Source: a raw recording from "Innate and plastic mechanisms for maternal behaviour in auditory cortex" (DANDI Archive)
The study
Mouse pups away from the nest emit ultrasonic distress calls, and virgin females can learn to retrieve them while co-housed with a mother and litter. The authors imaged calcium in excitatory or inhibitory neurons of the auditory cortex of females while playing tones, recorded pup calls, and calls morphed to be faster or slower, to ask how much call sensitivity is innate and how experience and oxytocin shape it.

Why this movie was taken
It is one of many raw recordings, not chosen for what it shows. This C57BL/6 pup-naive virgin was never co-housed; she is a control for hearing calls under the microscope on three consecutive days, here day 3. Tempo-morphed calls (changed interval between syllables; the file name suggests a set made from call 61f, which the notes list as prototypical) were played; sound times are not stored. One grey panel: in vivo two-photon imaging of a calcium indicator (type not given) in excitatory neurons; brighter means more calcium, which rises with firing. Raw frames 403-636 of 2020, 3.9 frames per s, 58.11 s; clip time starts at 0. Running mean of 7 frames (1.8 s) and 1.3 px smoothing blur brief events; fine flicker is photon noise. No motion or bleaching correction; scale unknown; possibly rotated or mirrored.

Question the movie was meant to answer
Do excitatory neurons in a naive female's auditory cortex change calcium while tempo-morphed pup calls are played, and if so which cells and when?

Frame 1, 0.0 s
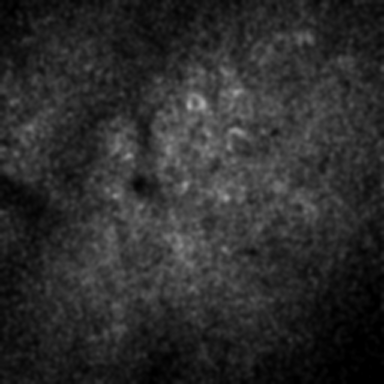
The tissue is a patch of auditory cortex in a living, pup-naive female, where excitatory neurons carry a calcium indicator. In such neurons, sound-driven input from thalamus and neighbouring cortex depolarises the membrane; spikes open voltage-gated calcium channels, calcium enters, and pumps, exchangers and buffers clear it over hundreds of milliseconds to seconds. Brightness therefore follows recent firing, with a lag. Varying the interval between syllables asks whether this untrained circuit responds to pup-call rhythm, which in other work becomes more broadly represented with maternal experience.

At this moment no cell body stands out as strongly active. A few somata show as rings around dark centres, the clearest in the upper middle of the field with a partial ring below and to one side of it, because the indicator fills the cytoplasm and is probably kept out of the nucleus. The haze between them is neuropil, the mesh of dendrites and axons, which can also carry calcium signals. The dark round gap and dark bands are probably blood vessels, which hold no indicator and shadow tissue beneath. One frame cannot separate resting calcium from indicator level, so the brighter rings may simply express more, and this serves as a starting reference, not proof of silence.

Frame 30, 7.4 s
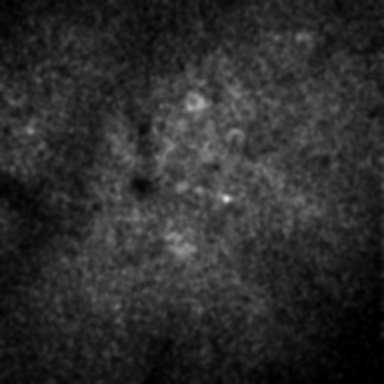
One small neuronal compartment has probably raised its calcium, while the surrounding population shows no shared response. A compact spot in the middle of the field, faint until about 3.6 s, brightens by 4.9 s and stays bright through 7.4 s, longer than the 1.8 s averaging alone would stretch a brief event. It is much narrower than the ringed somata, so it is more likely a process crossing the plane, perhaps the apical dendrite of a deeper pyramidal neuron, than a cell body. There, back-propagating spikes or local dendritic spikes could open voltage-gated calcium channels, and repeated events would keep calcium high.

A slight focus shift is the main rival explanation: a patch below the spot becomes more distinct, small spots emerge toward the vessel, and a cluster across the vessel fades, although the vessel barely moves sideways. The clearest ringed soma shows no sustained rise. Without sound times, none of this can be tied to a call.

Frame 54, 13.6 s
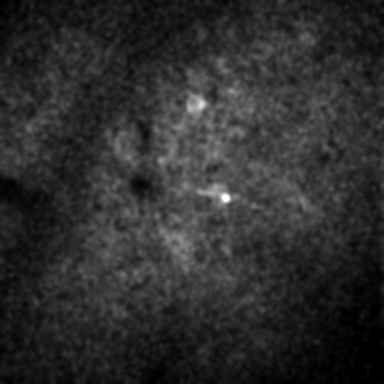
The neuron behind the bright spot has probably fired again, more strongly, and this time calcium rises along its branches too. The spot dims from about 9.5 s and is weakest at 12.5 s, as pumps and exchangers would clear calcium once firing slackened. Within about a second, blurred by averaging, it then becomes brighter than at any earlier moment. A thin process running from it toward the vessel lights up too, with a hazy patch alongside and a faint extension on the other side. The process was faintly traceable earlier, so calcium is filling an existing dendrite rather than the dendrite growing.

This strengthens the dendrite reading: the spot may be a trunk or branch point giving off side branches. Joint brightening suggests a back-propagating burst or a regenerative dendritic calcium spike, which this frame rate cannot separate. The clearest soma also brightens, by about a fifth, starting near 12 s, before this burst, and strongest along one edge. That may be a modest calcium rise in a second neuron, but the partial ring and lower patch blur, so a focus shift could also have exposed more of its cytoplasm. Drift alone poorly explains the far larger rise in the active neuron. Any link to a call is unknown.

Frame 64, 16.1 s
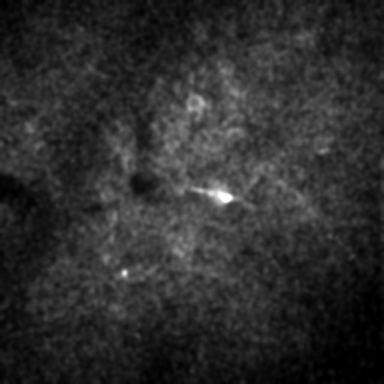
The same neuron has probably been driven into a further burst after a short pause, with its calcium rising and falling as one unit. The bright body and its process stay high until about 14.8 s, dim together by 15.6 s as calcium is cleared, then rebound by 16.1 s, with signal now running out both sides. This shared time course supports one connected cell. The body now looks broader and tapers into the process, so my dendrite reading is less secure: it could be a branch point, or the edge of a small soma grazing the plane.

A second compact spot, on the far side of the dark vessel gap, appears by 14.8 s and is brightest at 16.1 s. It does not share the first cell's dip, so it is probably a separate neurite. The neuropil brightens too, by about 2 to 6% in different parts of the field near 14.6 s, and around the active neuron it dips and recovers with that cell. Weak shared input, arousal or a small movement could each do this. The clearest soma dims back toward its earlier level while its ring sharpens, so no other soma visibly joins the burst.

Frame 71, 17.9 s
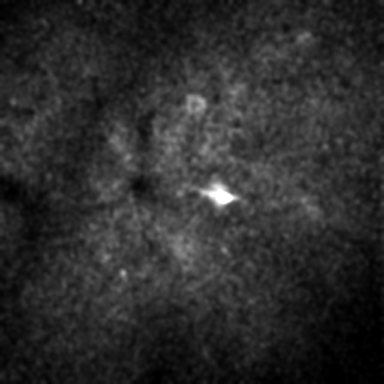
The active neuron reaches a high, broad calcium peak, and the signal now fills a body about as wide as the clearest ringed soma. It broadens from a tapered wedge into a diamond by 16.9 to 17.4 s, with processes leaving opposite corners. My early reading of an isolated dendritic trunk now looks less likely than a soma with its proximal dendrites, though a thick branch point remains possible. The peak need not mean continued firing: the processes stay high for about one averaging window, 1.8 s, and the body saturates the display, so one short burst would look much the same. No dark nucleus shows, perhaps because the bright signal hides it.

By 17.9 s the processes have shortened while the body stays bright. Thin dendrites, with more membrane per volume, can clear calcium sooner, but focus drift is a strong rival: a partial ring and long thin neurites nearby also fade, and the vessel edge softens. Drift may also explain some of the broadening and the second spot's dimming. The clearest soma stays steady, so somatic activity remains sparse.

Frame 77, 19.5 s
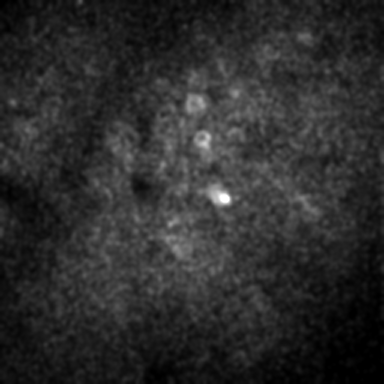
The active cell is losing the calcium signal in its processes and much of its body, while one compact part stays high. Pumps and exchangers can clear thin dendrites quickly, and both processes fade almost completely by 19.2 s. The diamond resolves into a small bright spot beside a dimmer patch, so my reading of a single uniformly filled soma is now less secure: the spot may be a dendritic trunk next to or overlapping another part of the cell. Focus drift could also separate them, and averaging makes the fading look more gradual.

A second excitatory neuron has probably fired: its ring, just below the clearest soma, jumps by nearly half in one frame between 18.7 and 18.9 s and climbs further by 19.5 s, with a short tail. Its dark centre fits cytoplasmic indicator around a nucleus. Spikes opening voltage-gated channels can raise calcium this fast. A brief focus shift should disturb other structures as well, yet the clearest soma, the partial ring beside it and the vessel gap show no matching step. That selectivity favours firing in one cell over a shift, without ruling the shift out. There is no shared somatic response.

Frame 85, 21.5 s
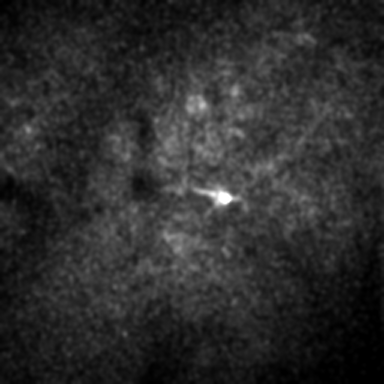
The active neuron has probably fired another burst after a lull, with calcium rising in several of its branches together. Up to 20.7 s its compact bright part shrinks and the dim patch beside it fades, as expected if pumps and exchangers outpace entry. By 21.2 s the body rebounds and the process toward the vessel lights up; by 21.5 s signal also marks an opposite process that seems to bend away and a thinner one below. Several branches meeting at one body fit a small soma or a dendritic branch point, with spikes spreading into them. A long neurite also appears nearby, so refocusing may expose some branches, but the body's rise favours real calcium entry.

The second ringed neuron's event was brief. Its ring drops abruptly between 20.5 and 20.7 s, one averaging window after it appeared, so the true signal lay mostly within about a quarter of a second, with a weaker tail of a few tenths. A sharp rise with a short tail fits a few spikes reported by a fast indicator; some such indicators halve within 0.3 to 0.4 s in mouse visual cortex [PMC4846379]. A momentary movement remains possible, but no neighbour changed with it. No shared somatic response appears.

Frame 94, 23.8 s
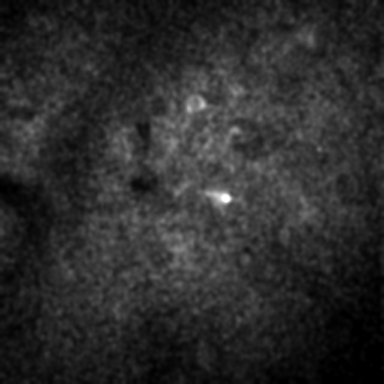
The active neuron reaches a broad calcium peak and then loses most of it, except in one compact compartment. Its body and branches stay bright together from about 22.0 to 22.8 s, but this plateau, like the whole event, lasts little more than one averaging window, so a single short burst would look the same as continued firing. By 23.6 s the opposite process has nearly gone and the body has faded to a dim wedge beside a small bright spot, as clearance by pumps and exchangers would produce after firing slackened.

The imaging plane may have moved slightly too: over the same second the clearest soma changes from a filled disc to a ring with a dark centre, and two long neurites fade. The plane may then cut a narrow trunk beside the branching body, which would help explain why the spot persists. Refocusing is unlikely to be the main cause of the rise, since body and branches brightened together by far more than anything around them. Neuropil near the active neuron also gains about 4 to 5% near 22.3 s, but more distant tissue does not. No other soma clearly joins in.

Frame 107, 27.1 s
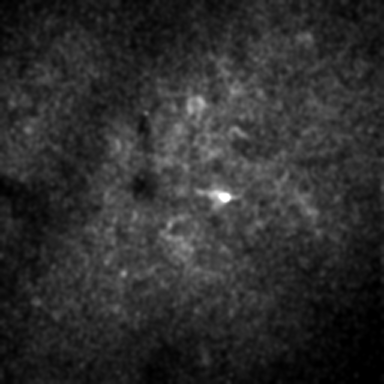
The active neuron has probably gone through another cycle of calcium clearance and renewed entry. Its compact part, which outlasted the rest at 23.8 s, now dims too, reaching a low around 24.8 to 25.6 s, as pumps and exchangers would produce once firing slackened. It recovers slightly by 26.1 s, then brightens and broadens by 27.1 s, when signal also fills the process toward the vessel and a shorter one opposite. The spot is therefore not held permanently high: it falls and rises with its branches, supporting one connected cell. Lows near 12.5, 15.6, 20.7 and now about 25 s suggest repeated bursts, whether driven by calls, by spontaneous activity or by brain state.

Refocusing may exaggerate this cycle. The clearest soma blurs during the low and regains its ring during the recovery, while the partial ring below and to one side of it sharpens and another partial ring appears near the lower patch. I would not count that ring as a newly active neuron on this evidence. The neuropil is also beginning to brighten, by up to about 3% at 27.1 s, so a weak shared rise may be starting.

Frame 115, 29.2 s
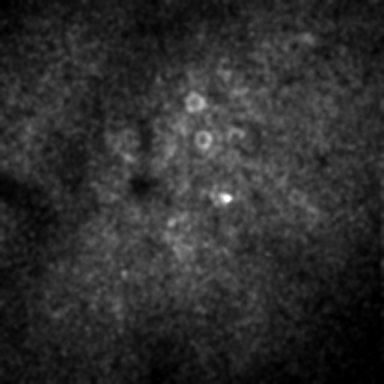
A second excitatory neuron, just below the clearest soma, has probably fired as the active cell wound down. Its cytoplasmic ring is faintly in view from about 27.1 s, then brightens sharply between 28.9 and 29.2 s, while no other structure makes a matching jump. That selectivity favours calcium entry through voltage-gated channels over a focus shift, as it did for this same ring at 18.9 s. The active neuron keeps its branches bright until about 28.4 s, then loses them and most of its surrounding body, leaving a compact core, as clearance after firing slackened would produce.

A broader rise comes first. Near 28 s the neuropil brightens by about 2 to 7% in different parts of the field, the clearest soma gains about a quarter, and the arc near the lower patch sharpens, all subsiding by 29.2 s. Weak shared input or a change in arousal could raise calcium in many processes together; in visual cortex, neuropil activity is coherent over long distances [PMC5519560]. A movement bringing more of these cells into the plane is a real alternative, because shapes sharpen as they brighten. The second ringed neuron's jump comes afterwards, so it is separate from this shared change.

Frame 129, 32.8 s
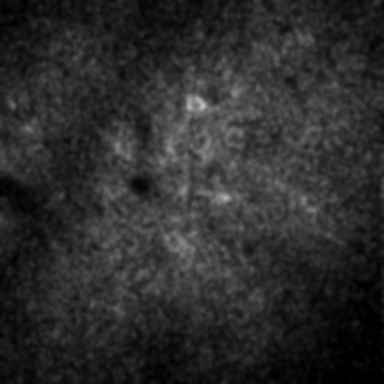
The active neuron goes quiet again, its calcium falling to one of its lowest levels so far. Its compact core dims gradually through 31.5 s, then weakens to a faint, broader patch by 32.3 to 32.8 s, with a dim process toward the vessel. Pumps and exchangers outpacing entry after firing slackens would produce this slow fall.

The second ringed neuron's event ends as briefly as its first. Its ring stays bright through 30.5 s, drops by 31.0 s and is almost lost by 32.3 s. Averaging stretches this: the underlying signal rose over about half a second and faded over a similar time. The same cell has now brightened twice with a fast rise and a short tail while its neighbours stayed level, so two brief bursts are more likely than two identical focus jumps, although movement is not excluded.

The plane may still drift. The clearest soma goes from ring to filled disc and back, and a long neurite emerges. The partial ring below and to one side of it opens into a fuller, faint ring, so it is probably the rim of another soma. No shared response appears.

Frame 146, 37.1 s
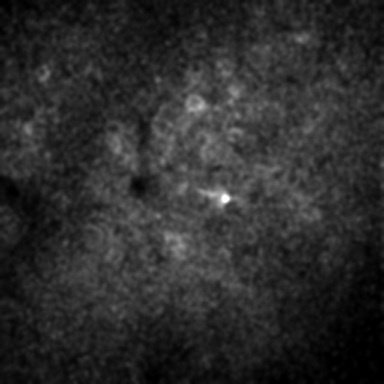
The active neuron has probably fired again after its quiet spell, and calcium has re-entered both its compact core and its branches. The core begins to recover by 33.5 s, is strongly bright by 34.3 s and stays high through 35.6 s, with signal along the process toward the vessel and a short one opposite. The long neurite and the clearest soma stay in view during the first part of this rise, so refocusing alone is a poor explanation, and voltage-gated entry during a burst fits better.

By 36.4 s the core shrinks and its branches dim, as clearance would produce. By 37.1 s the branch nearest the core brightens sharply again, probably from further spikes. The core now stays narrow rather than widening into a diamond, which favours a dendritic trunk or branch point over a soma in this plane.

The long neurite fades after 34.3 s and a small ringed soma emerges beyond the vessel by 37.1 s, so focus probably still drifts. No shared response appears.

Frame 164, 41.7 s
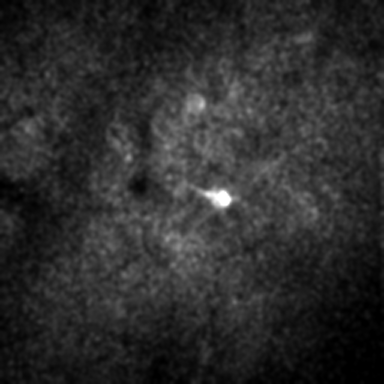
The active neuron probably fires two more bursts, with a lull between them. Its core and the process toward the vessel brighten together by 37.9 s and stay high through 38.7 s, then fade to a low at 40.2 s as pumps and exchangers outpace entry. By 41.0 s calcium is high again, and by 41.7 s it fills a broad body with the process and a faint opposite branch.

The broadening itself may be partly refocusing. As at 22.0 to 22.5 s, the wide body coincides with the clearest soma becoming a filled disc and long neurites emerging; narrow cores have often accompanied its ringed view. My 37.1 s preference for a trunk or branch point was therefore too firm: the plane may move between a trunk and a nearby soma of the same cell.

The first burst has company. Around 38 s the lower patch brightens briefly and the neuropil gains up to about 4% in parts of the field, then both subside. The compact spot across the vessel gap, first seen near 16 s, returns and peaks near 39.5 s, so it is probably a recurrently active neurite. None of these follows the second burst, so they are not simply part of the active cell.

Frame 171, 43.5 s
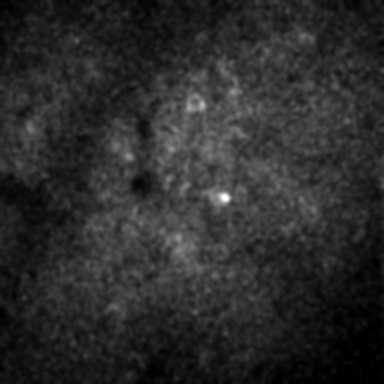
The active neuron leaves its broad calcium peak, and within about two seconds only a compact core stays bright beside a dim wedge. Clearance after firing slackens probably contributes, but the order of loss fits poorly with clearance alone. Thin dendrites should empty before a thicker body, yet the body narrows first, by 42.2 to 42.5 s, while the process toward the vessel is still long. That process is then almost entirely lost by 43.0 s, abruptly given the averaging.

Meanwhile the clearest soma again turns from a filled disc into a ring, and a faint ring emerges just beyond the core. This supports the 41.7 s idea that the plane moves between a narrow trunk and a broader part of the same cell, so the fall need not mean that firing stopped.

A faint ring below the clearest soma, probably the second ringed neuron, appears around 42.0 to 42.2 s and fades without a strong rise, more like refocusing than firing. No shared response appears.

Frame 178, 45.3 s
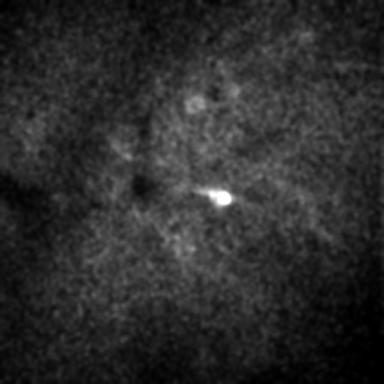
The active neuron probably fires a strong new burst, raising calcium in its process and then across its body. The process toward the vessel is faint at 43.8 s and distinct by 44.0 s, while the clearest soma is still a ring and the background looks little changed. The core and process then brighten and broaden together through 44.5 s. This order favours voltage-gated calcium entry, with spikes invading the dendrite, over refocusing alone as the start of the rise.

Refocusing probably adds to the later part. From about 44.8 s a long neurite emerges between the vessel and the lower patch, a dark gap opens beside the clearest soma, and that soma fills in by 45.1 to 45.3 s. This repeats the pairing of a broad body with a filled neighbour. The process now meets the body through a bright shoulder, perhaps a thick dendrite base, and a faint opposite branch returns. No other soma shows a comparable rise, so activity remains sparse.

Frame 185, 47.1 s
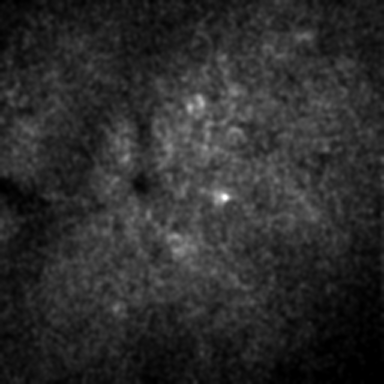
The active neuron comes down from its strong burst, and calcium signal drains from its body and process until mainly a compact core remains. Unlike the fall at 43.5 s, body and process shrink together: the bright shoulder and outer process dim by 46.1 s, the process is a faint stub by 46.8 s, and by 47.1 s the core sits beside a dim wedge. Joint loss fits pumps and exchangers clearing calcium after firing slackened. The decline lasts about one averaging window, however, so the real drop could have been faster.

The plane probably moves as well. The clearest soma turns from a filled disc into a broken ring, while the partial ring below and to one side of it, a ring at the lower patch and a very faint one above all become clearer. Their cytoplasm coming into focus explains this better than several neurons firing weakly together. The clearest soma's rim does brighten, but its dark centre opens at the same time, so I would not call it a response. No convincing shared response appears.

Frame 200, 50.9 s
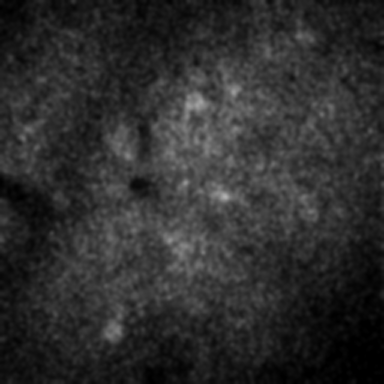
The active neuron probably fires another burst and then goes quiet. Its core brightens and rounds out into a compact body by 48.4 s and stays high through 49.2 s, while the clearest soma is still a ring at 48.4 s. This weakens my pairing of a broad body with a filled neighbour and favours voltage-gated calcium entry at the start. The process toward the vessel lights up only weakly, with a curved neurite segment beyond it. From 49.7 s the core shrinks, leaving a dim patch by 50.9 s, as pumps and exchangers would produce after firing slackened.

Another soma emerges as a disc far below the vessel gap, faint at 50.2 s and clear by 50.9 s. It may have fired, but the clearest soma has filled in, the lower patch's ring has blurred and the vessel gap has sharpened, so a plane shift is a strong rival, and could also deepen the core's fall. No shared response appears.

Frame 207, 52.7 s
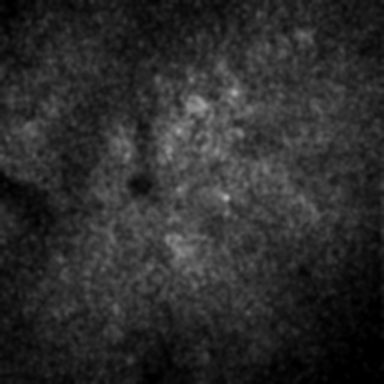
The active neuron stays in its low-calcium phase, with no convincing new burst. Its core and the patch beside it dim to a low around 51.5 to 51.7 s, as pumps and exchangers would produce with little firing. By 52.2 to 52.5 s a narrower, sharper spot stands out, but the process toward the vessel does not light up with it and the spot weakens slightly by 52.7 s. Without the branch signal that accompanied earlier bursts, this is more likely the narrow trunk coming back into the plane than strong renewed entry.

The soma far below the vessel gap fades steadily from about 51.5 s and is close to its resting level by 52.7 s. Its smooth rise and fall, above half its peak for about 2.3 s, is not the square pulse that one bright frame would leave after averaging, so its signal was raised for roughly 1.5 s. A short train of spikes followed by clearance could do that. Ring-like outlines sharpen below the clearest soma and the round vessel gap widens at the same time, so a slow passing shift of the plane fits equally well. I would leave this soma undecided. No shared response appears.

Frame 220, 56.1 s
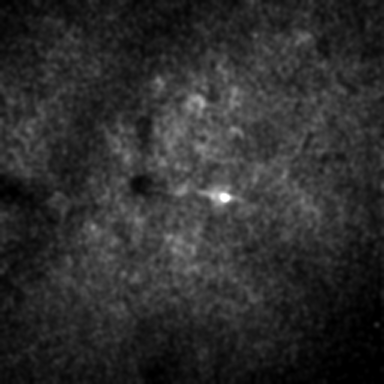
The active neuron breaks a lull of roughly five seconds with a sudden, strong burst. Its core stays low through 55.6 s, mostly a dim patch around a weak spot, as expected with little firing. By 56.1 s the core is intensely bright, and calcium signal fills the process toward the vessel, including a brighter swelling at its base, and a thinner process opposite. Joint entry into core and branches fits spikes opening voltage-gated channels along connected dendrites. Because averaging spreads any step over 1.8 s, the underlying rise was probably larger still.

This is among the cleanest bursts so far: the clearest soma and the partial ring below and to one side of it look nearly the same at 55.6 and 56.1 s, so refocusing alone is a poor explanation. Focus did drift earlier, when ring-like outlines below that soma blurred by 54.3 s. No other soma joins in, so activity remains sparse, and whether a call drove it is unknown.

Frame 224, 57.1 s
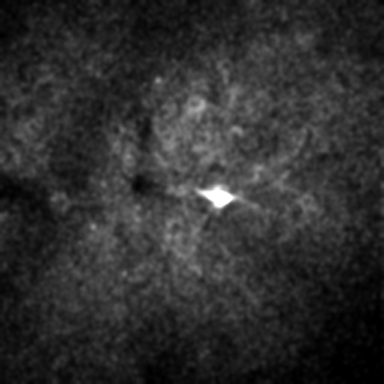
The active neuron's burst grows into a broad calcium peak, filling what is probably its soma and the bases of several dendrites. The core and the dimmer wedge beside it merge by 56.3 s, and by 56.6 s they form a wide diamond that stays high through 57.1 s. Processes taper from its two ends, and a faint third one trails below by 56.8 to 57.1 s. Spikes opening voltage-gated channels across all these connected parts would produce this. The averaging may stretch one abrupt rise over this second, and the saturated display would hide a dark nucleus.

The clearest soma stays a ring throughout, so a broad body does not require that neighbour to look filled, as I suggested at 41.7 s. The surrounding neuropil brightens with the burst, by about 2 to 7% in different parts of the field by 57.1 s, including tissue far from this cell. Shared synaptic input or arousal could raise calcium in many fine processes together. Movement could contribute, since a dark gap opens above the body, a ring sharpens at the lower patch and a neurite emerges on the side away from the vessel. The rise is small, and no second soma bursts with this one.

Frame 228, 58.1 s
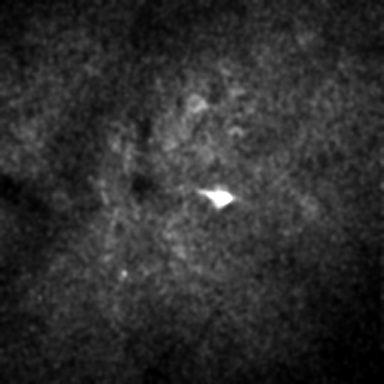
The active neuron still holds high calcium in its body as the clip ends, while its thinner branches begin to lose signal. The opposite process, long at 57.1 s, shrinks by 57.6 s to a faint stub at 58.1 s. The process toward the vessel thins and the trace below nearly vanishes, but the body narrows only slightly. Dendrites, with more membrane per volume, can clear calcium sooner once firing slackens. Saturation could hide an early fall in the body.

The plane may drift too: the neurite away from the vessel fades, the dark gap above the body closes and the lower patch's ring blurs. The compact spot across the vessel gap brightens again by 57.3 s and persists. It was also bright near 16 and 39.5 s, each time during or just after a burst, so it may be a separate neurite sharing input with this cell. The neuropil rise is subsiding.

Over this clip, one excitatory neuron shows convincing repeated calcium rises, and a second, ringed neuron probably fired briefly near 19 and 29 s. Faint diffuse rises accompany some bursts, without a shared somatic response. Without sound times, calls cannot be separated from spontaneous activity as the cause.

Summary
Excitatory neurons in auditory cortex take in calcium through voltage-gated channels when they spike, and pumps and exchangers then clear it, so indicator brightness follows recent firing with a lag. At 0 s no cell stood out. One neuron then went through repeated calcium rises. A compact spot brightened by 4.9 s, and by 13.6 s signal also filled a process. Further rises came around 16 to 18, 21 to 23, 27 to 28.4, 34 to 35.6, 37 to 38.7, 41 to 42, 44 to 45.3 and 48.4 to 49.2 s. Lows fell near 12.5, 15.6, 20.7, 25, 32.8 and 40.2 s. After a lull from about 51 s, the strongest-looking burst began by 56.1 s and still filled the body at 58.1 s. Body and branches often rose together, which supports one connected cell, probably a soma with its dendrites. A second ringed neuron probably fired briefly near 19 and 29 s: its ring jumped while its neighbours did not, and faded within about half a second once averaging is allowed for. The neuropil brightened by a few percent with some bursts, most clearly near 14.6, 28 and 57 s. Slight focus drift probably altered some shapes.

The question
The movie answers this partly. At least one excitatory neuron in this naive female changes calcium during the recording: it is faint at 0 s, bright at 19.5 s, dim again at 32.8 s and very bright at 58.1 s. The rise at 56.1 s is the firmest evidence, because neighbouring somata looked nearly unchanged. A second neuron probably adds two brief events. The clearest soma brightened by a fifth to a quarter near 13 and 28 s, which could be calcium or focus. No somatic response was shared across the population, although averaging and noise could hide weak or brief ones. Sound times are missing, so the movie cannot show whether calls or their tempo drove the rises, and it has no silent or post-co-housing comparison.

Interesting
1. One neuron bursts repeatedly while its neighbours are mostly quiet. What looks like the same cell also bursts in another recording from this day and, once strongly, on the day before, when prototypical calls were played. That makes a response to altered tempo alone unlikely, but it could still be call-tuned, a spontaneous burster, or an unhealthy or over-expressing cell. I am confident of the contrast but not of its cause. Silent periods, aligned sound times and a check for indicator in its nucleus would help separate these.

2. A compact core often outlasts the broad body and branches, as at 19.5 and 47.1 s. It may be a dendritic trunk beside the soma that holds calcium longer, or simply the part left in a shifted plane. I am unsure which dominates. A z-stack and fast multi-plane imaging, ideally with a calcium-insensitive label, would show which.

3. Diffuse neuropil rises of roughly 2 to 7% accompany some bursts, near 14.6, 28 and 57 s, but not others, such as 45 and 48.4 s. Neuropil activity is coherent over long distances in visual cortex [PMC5519560], so shared input or arousal is plausible here, but brain movement could mimic it. I am confident of the brightening and unsure of its cause. Recording running and pupil size alongside a motion reference would test it.

